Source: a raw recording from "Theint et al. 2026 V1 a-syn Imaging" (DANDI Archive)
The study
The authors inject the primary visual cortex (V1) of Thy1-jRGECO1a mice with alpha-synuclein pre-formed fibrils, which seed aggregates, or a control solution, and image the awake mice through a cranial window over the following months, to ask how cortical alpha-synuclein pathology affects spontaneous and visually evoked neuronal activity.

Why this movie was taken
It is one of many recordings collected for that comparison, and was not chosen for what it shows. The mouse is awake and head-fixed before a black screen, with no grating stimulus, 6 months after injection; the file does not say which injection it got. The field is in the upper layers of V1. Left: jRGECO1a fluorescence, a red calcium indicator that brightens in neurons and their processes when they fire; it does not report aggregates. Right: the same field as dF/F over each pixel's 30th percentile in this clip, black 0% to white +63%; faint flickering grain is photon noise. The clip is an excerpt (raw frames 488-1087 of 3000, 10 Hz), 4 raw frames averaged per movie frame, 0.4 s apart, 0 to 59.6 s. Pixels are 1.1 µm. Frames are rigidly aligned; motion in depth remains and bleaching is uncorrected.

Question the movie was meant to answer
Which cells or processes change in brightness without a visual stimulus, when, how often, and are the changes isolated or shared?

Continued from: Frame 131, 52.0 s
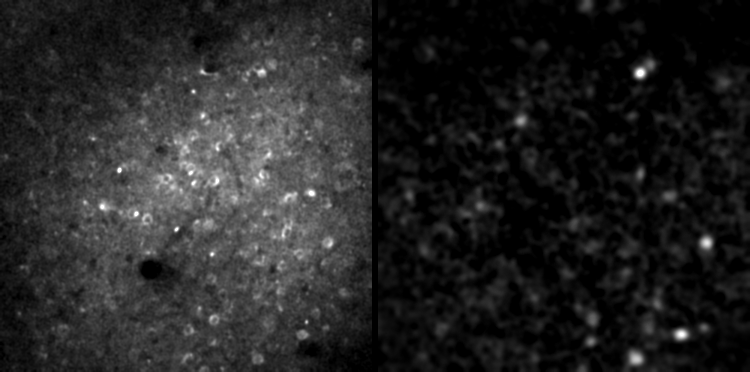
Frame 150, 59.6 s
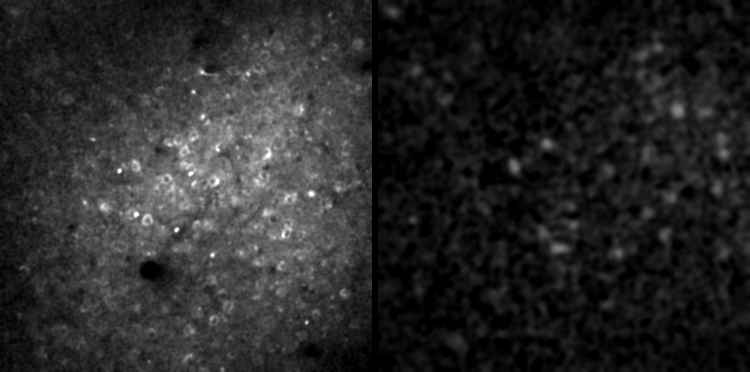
The network keeps firing in brief, mostly separate bouts while shared neuropil activity swings widely. The right-hand soma favoured at 52.0 s brightens further to a peak at 52.4 s and is weaker at 53.2 s, the tail expected after a burst. The lower-right cell stays strongly raised through 52.4 s and then fades, so it probably fired for about a second. The plane settles by about 53.6 s.

At 54.4 s four well-separated somata are bright together: one in the lower field, one beside the vessel, one right of the central cluster and one at lower left. All four were active earlier in the clip, which favours renewed firing over chance entry into the plane. The strongest, in the lower field, keeps its ring before and after; its rise is largely gone by 55.2 s and modest again at 57.2 s. An upper neuron fires just after them, at 54.8 s.

Neuropil falls at 56.0 s, recovers at 57.2 s and is lowest from 58.0 to 58.8 s, about 10% below baseline, with somata sharp, the plane steady and almost none active. Its return by 59.2 s rules out bleaching as the cause, and reduced shared input is the likelier reading. The clip ends with only weak, scattered somatic rises.

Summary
Excitatory neurons in upper-layer V1 fire without a grating, driven by recurrent, thalamic and arousal-related input. Spikes admit calcium, which jRGECO1a reports as a fast rise and fast decay: strong somatic transients here fall to about half in 0.4 s and under a fifth in 0.8 s. Over 59.6 s, firing was mostly sparse and moved among different neurons. Convincing transients, with the soma in view, came from a neuron beside the vessel (2.4 s), a lower-field neuron (9.2, 33.6 and 54.4 s), an upper-right neuron (15.6 s) and an upper-left neuron (47.6 s). A few cells fired repeatedly, above all one right of centre (nine bouts from 8.8 to 47.2 s) and one in the upper field (32.8 to 49.6 s, strongest 36.8 to 43.6 s).

Neuropil swung between about 10% below and 17% above baseline. Troughs came near 6.0, 16.0, 19.2, 36.0, 38.8, 56.4 and 58.4 s; the largest rises came at 1.2, 4.4, 29.6, 50.0 and 51.6 s. The tissue shifted in depth briefly at 4.4 and 12.8 s and for longer at about 29.6 to 35 s and 48.4 to 53 s. Motion does not explain the neuropil rises well: those at 1.2, 7.6 and 22.4 s came in a steady plane, and those at 29.6, 50.0 and 51.6 s subsided while the tissue was still displaced. They are probably brief shared volleys, some accompanied by movement.

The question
The movie answers this partly. Individual somata brighten in most frames, usually about four at a time, with a changing membership. Of 148 sites that brightened, 53 passed 25% once, 30 twice and 31 three or more times; some of these are cells that entered the plane. Clear isolated examples are 2.4, 15.6 and 44.4 s. Overlap occurs at 0.8, 20.0, 25.2 and 54.4 s, and about sixteen cells brighten at 51.2 s, more than independent timing predicts, though in a displaced plane. One coincidence does not show connection or common input. Diffuse neuropil changes are widely shared, and in steady-plane frames somatic firing is scarce when neuropil is low (about 0.8 active cells per frame, against 4.3 at middle levels), yet only slightly greater when it is high (5.2). Single axons or dendrites cannot be followed. No effect of alpha-synuclein can be inferred.

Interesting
1. A minority of neurons fires again and again, as at 8.8 to 18.4 s right of centre and 36.8 to 43.6 s in the upper field. They could be more excitable or receive stronger recurrent input. I am fairly sure they fired repeatedly, but not of the cause. Track them across the full recording and sessions, with volumetric imaging, then make patch recordings.

2. Neuropil swings over seconds are only partly matched by the visible somata: its troughs nearly silence them, but its peaks recruit few extra cells. Withdrawal of long-range or arousal-linked input could do the first, while the peaks may be calcium in dendrites and in axons of cells outside the plane. I am moderately confident the swings are real, because the unresponsive bright spots do not brighten and dim with them and the plane is often steady. Record pupil, locomotion and a calcium-independent reference fluorophore, and image axons and dendrites separately.

3. Several small, very bright spots persist through the clip without dF/F rises. They are probably jRGECO1a trapped in lysosomes, which is known for this indicator (PMC4846379) and for these Thy1 lines (PMC6181368); lipofuscin is the alternative. I am fairly sure they are not typical firing somata. Test emission spectra, unlabelled littermates, and LAMP1 and phospho-synuclein staining of the same tissue.

